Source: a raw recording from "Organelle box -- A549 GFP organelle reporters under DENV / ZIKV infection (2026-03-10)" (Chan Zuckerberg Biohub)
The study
Live A549 human lung adenocarcinoma cells, each well carrying one GFP-tagged organelle marker (NPM1, H2BC21, ACTB, SLC3A2 or G3BP1), were imaged in 3D every 6 h on a spinning-disk confocal, in two uninfected wells, one Dengue-infected well and one Zika-infected well.

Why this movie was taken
It is one of 16 Zika fields (well D2) with the H2BC21 marker, to be set beside 31 uninfected fields (wells A2, B2) and 16 Dengue fields (well C2). It was not chosen for what it shows and may be uneventful. Left panel: GFP-H2BC21, a chromatin marker, as a maximum projection that may not span the whole cell depth; gamma 0.7, fixed contrast, brightest parts can saturate. Right panel: label-free phase of the same field, one plane, reconstructed from brightfield. 0.353 µm per pixel. Only 4 frames, at 0, 6, 12 and 18 h after the first; filming began a few hours after virus was added, exact delay and dose not given. No channel reports which cells are infected. Cells can move, divide or detach unseen between frames. Bleaching, drift and focus are uncorrected. Fields of one well may overlap and are not independent replicates.

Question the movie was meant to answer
In a Zika-exposed well, do the chromatin, shape and number of the cells change over 18 h, and if so how, compared with uninfected wells?

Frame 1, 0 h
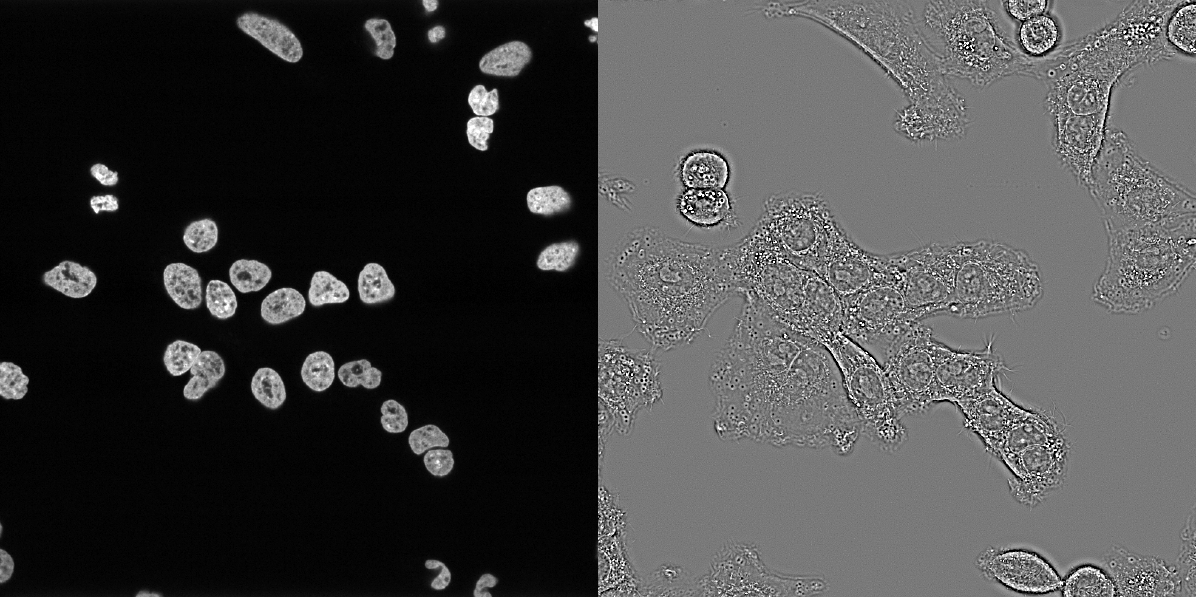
These A549 cells form a loose, subconfluent epithelial sheet, and GFP-H2BC21, a histone H2B built into nucleosomes, makes their chromatin visible. In a cycling cell, chromatin decondenses through interphase around nucleoli, which exclude the histone, then compacts at mitosis as the cell rounds up, and reopens as the daughters spread. Zika replicates its RNA on ER membranes in the cytoplasm, but its polymerase NS5 also accumulates inside nuclei (PMC6953166), so a nuclear effect could be direct or indirect. In other work, infected cells can show ER-derived vacuoles, a displaced or indented nucleus, slowed cycling and interferon responses. Death is slower: wild-type A549 cells kept their confluency for six days after a low dose, protected by RIG-I and interferon (PMC7349056). The experiment asks whether such changes emerge here.

At this point the population looks viable and proliferating. Most nuclei are smooth ovals with finely textured chromatin and dark nucleolar gaps, inside well-spread, granular cells joined in islands. One rounded couplet holds two small, bright, compact chromatin masses, as expected of daughters just leaving mitosis; the small paired nuclei in rounded cells at the top edge are probably similar. A few nuclei are lobed or curved. Two crescents lie in rounded cells at the bottom edge that meet at a narrow neck, which suggests sister cells still parting after division; irregular nuclei are also common in this aneuploid line. None of these shapes is evidence of infection, which nothing here reports.

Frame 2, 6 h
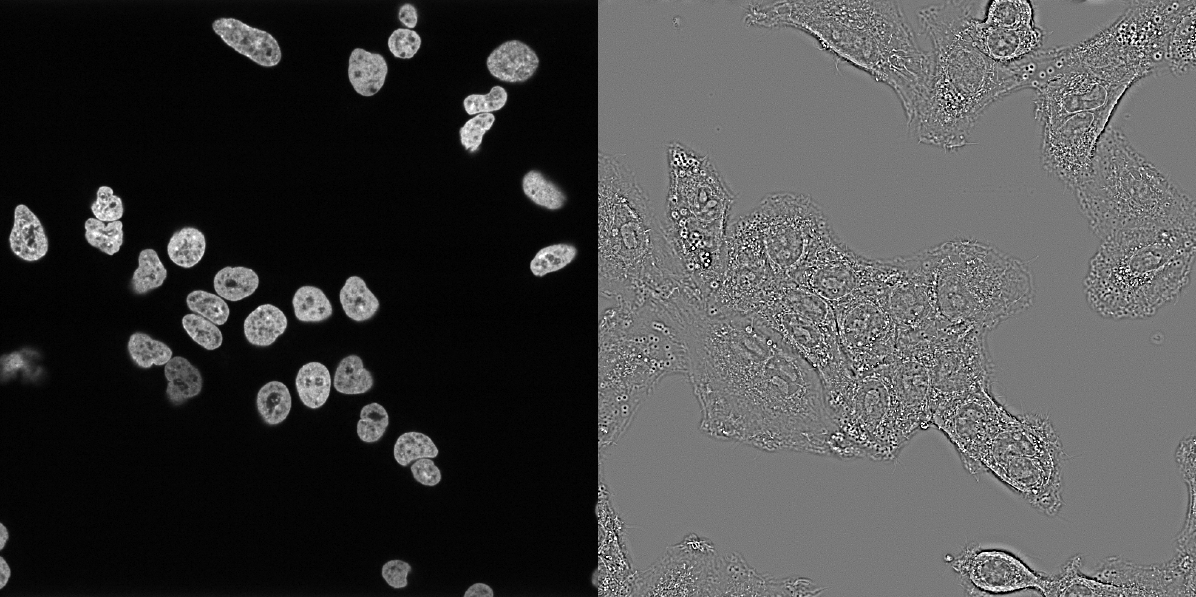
The population is still cycling and spreading, with no clear infection-related damage. The couplet beside the main island has completed mitotic exit: its two compact chromatin masses, about 60 µm² each at 0 h, have become nuclei roughly twice that size, decondensed and with open nucleolar gaps, still lobed, as the round daughters flattened onto the substrate. The couplet at the top edge has done the same, confirming that it too had just divided. Probably chromatin reopening and nuclear import swell each nucleus while adhesions and the actin cortex let the cell spread. At the bottom edge, the crescent nuclei have filled out, one into a bean, which favours the post-mitotic reading.

The bright lobed pair in the upper right island remains lobed, so its shape is not just a brief late-mitotic state. Inside the main island, two nuclei lie flat against each other and the count is one higher. This could be an unseen division, but two nuclei were already neighbours there at 0 h and the island has now joined the cells on its left, so a migrating neighbour explains it equally well.

The blurred nucleus at the left edge may simply sit outside the focal range. The vesicles or droplets in some cells are not specific to Zika, and no nucleus is clearly pyknotic or fragmented.

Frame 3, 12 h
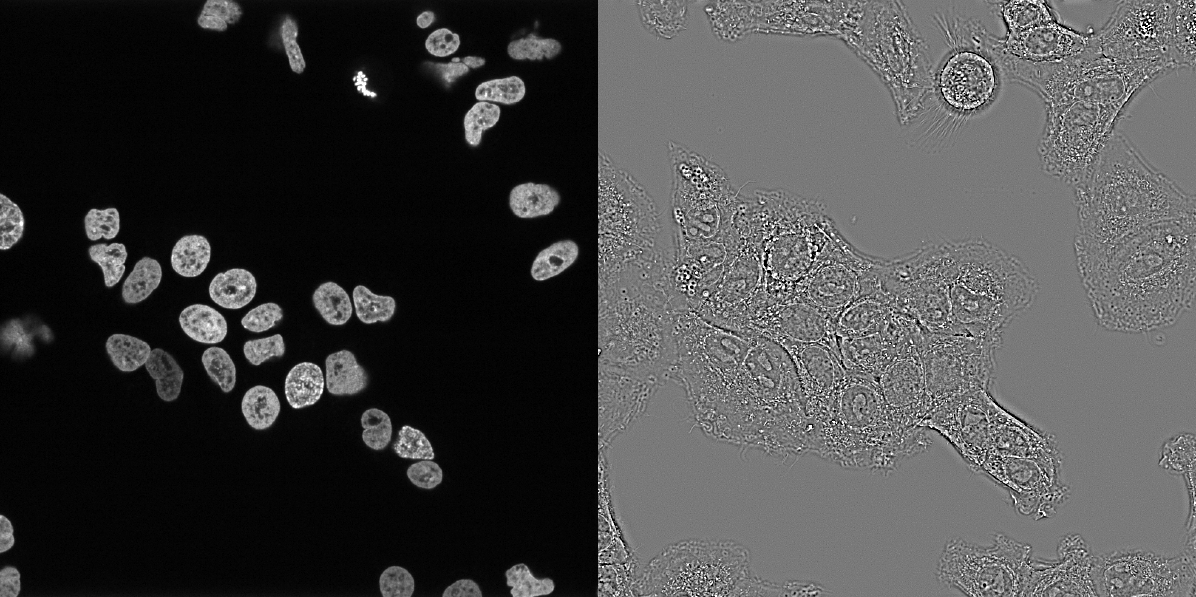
The Zika-exposed population is still dividing. Near the top, one cell has rounded up while retraction fibres hold it to the substrate, and its chromatin has compacted into a small, bright, ragged bar. This is probably prometaphase or metaphase; the smooth, unblebbed cell argues against apoptosis. In the main island, two smaller nuclei with notched edges now occupy the place of one round nucleus, most likely daughters of a division between frames. Two further divisions are probable in the flat cells along the top. The long nucleus at upper left has been replaced by two shorter, irregular ones. At upper right, two ragged nuclei stand where one large, round, evenly textured nucleus lay, with small chromatin bodies beside them that could be micronuclei from missegregated chromosomes. This upper right pair is blurred, so it does not establish death.

Where two nuclei were pressed together, they now lie apart and are unequal, about 196 and 141 µm². The larger has one of the highest chromatin signals in the island, as expected late in the cycle, so the two are probably not newborn sisters.

Two other nuclei have coarser, speckled chromatin and less distinct nucleolar gaps, perhaps late G2 or early prophase condensation, though stress could also alter chromatin. The couplet left of the island stays lobed, so its irregularity outlasts mitotic exit. Granules or vesicles ring one island nucleus, but they are not specific to Zika.

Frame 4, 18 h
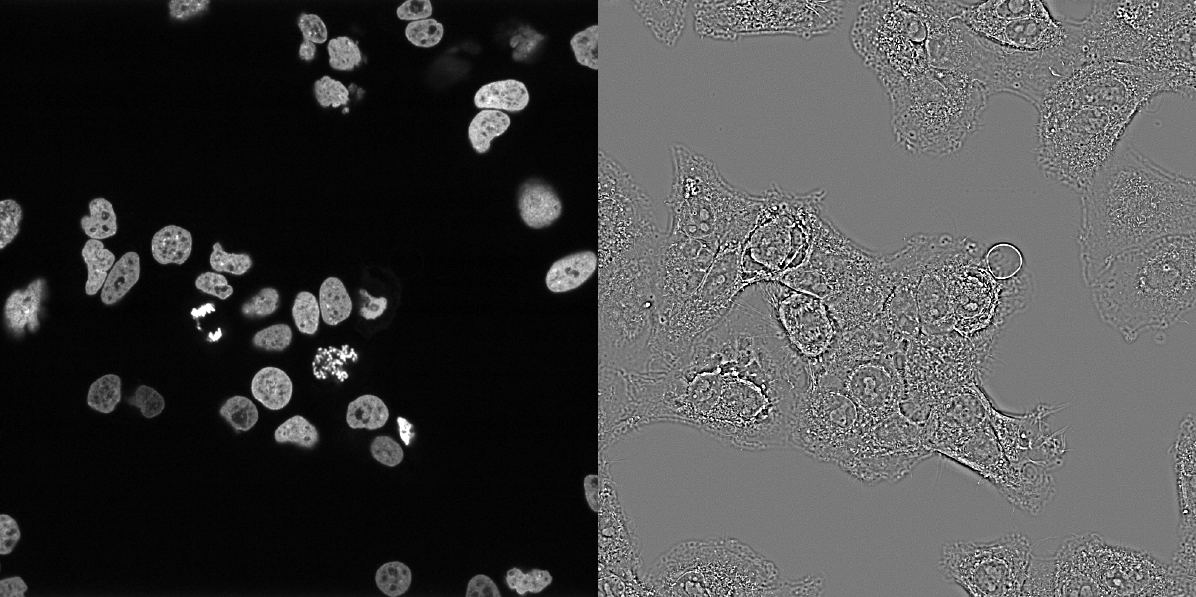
The population is still dividing, but chromosome segregation is faulty in places and first signs of possible cell death appear. The rounded cell from 12 h has probably produced the two flattened cells now near the top, since two similar-sized, ragged nuclei lie there, and small chromatin fragments beside them suggest micronuclei from mis-segregated chromosomes. In the main island, one large oval nucleus has given way to two smaller, notched ones, probably daughters of an unseen division. Below them, the larger nucleus of the earlier unequal pair has probably entered mitosis: its cell is in anaphase, not yet furrowed, with chromatin lagging between its two masses. Another cell has condensed its chromatin into separate clumps (late prophase or prometaphase), close to where a speckled nucleus lay, which fits late G2 there. Such errors are common in aneuploid cells.

On the island's right side, a crescent nucleus lies in a faint H2BC21 haze that fills a rounded cell beside a large membrane bubble, probably a dying cell leaking histone. Where the other speckled nucleus lay lower down, its chromatin has shrunk from about 137 to 52 µm², a smooth, bright wedge. It may be pyknotic, as its cell has not visibly rounded, but an edge-on metaphase plate remains possible.

Granular or vacuolated rings now surround several nuclei more sharply, including a probably binucleate cell. ER remodelling by Zika could cause this, but so could stress or rounding. Uninfected fields of this experiment also contain cells with perinuclear vesicle collars or large vacuoles, so the rings alone do not indicate infection.

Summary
These A549 cells stay attached, migrate in islands and keep cycling. H2BC21 shows their chromatin compacting for mitosis, then reopening as daughters spread and their nuclei expand. At 0 h a rounded couplet held compact chromatin; by 6 h its nuclei had roughly doubled in area and its cells flattened. The bright lobed pair at upper right, still lobed at 6 h, had become larger and smoother by 18 h, while the left couplet kept its notches, so nuclear reshaping outlasts mitotic exit to different degrees. At 12 h a cell rounded up with condensed chromosomes, and new pairs of irregular nuclei in the island and along the top suggested about three more divisions. By 18 h probable daughters with chromatin fragments had replaced the rounded cell, another notched pair had appeared in the island, one cell was in anaphase with lagging chromatin, and another had clumped, condensed chromatin. Several cells had sharper perinuclear granular rings. The crescent nucleus within a cytoplasmic H2BC21 haze and the compact bright wedge may mark death, but neither is conclusive.

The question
Partly. Visible nuclei rise from about 34 at 0 and 6 h to 37 at 12 h and 43 at 18 h; division contributes, but cells crossing the edges make this an approximate net count. Three uninfected fields rise 1.5 to 1.7-fold, against 1.3-fold here and 1.4 and 1.7-fold in two other Zika fields, so the ranges overlap and so few fields cannot show slowed growth. Chromatin changes mainly through mitosis, with possible segregation errors at 12 and 18 h and one or two possible deaths at 18 h. Most nuclei remain oval and textured; median nuclear area and outline are similar in the uninfected fields, which also contain lobed daughter nuclei, small extra chromatin bodies, blurred nuclei and vacuolated cells. The movie shows no widespread chromatin collapse or cell loss, and no change that can be attributed to Zika, because infection is unmarked.

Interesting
1. Chromatin fragments beside probable daughters at 12 and 18 h, and lagging chromatin at 18 h, suggest missegregation. I am moderately confident in the fragments at 18 h, but not in a viral cause. Zika raises the rate of laggards and micronuclei in neural progenitors (PMC5180086), yet aneuploid cells often missegregate, and small extra chromatin bodies occur in uninfected fields here. Faster imaging, lamin and centromere labels, and blinded scoring against uninfected wells would test this.

2. In the large, probably binucleate cell left of the island, one nucleus is already about half as bright as its partner at 6 h; both keep fading, and the dimmer one looks smaller and partly blurred at 18 h. A large nuclear pair in an uninfected field shows a similar twofold difference and also fades, so flat geometry, focus or bleaching probably explains much of it. Envelope damage or poor import is possible but unsupported. Full z-stacks, a membrane marker and a nuclear-import reporter would help.

3. Perinuclear rings surround several nuclei at 18 h, including that cell's and the crescent nucleus; one was forming by 12 h. Their appearance is clear; their identity is not. They could be virus-remodelled ER, stress vacuoles or early rounding, and vesicle collars and large vacuoles also occur in uninfected cells. Staining dsRNA or Zika NS3 with an ER marker, scored against uninfected wells, would separate these.

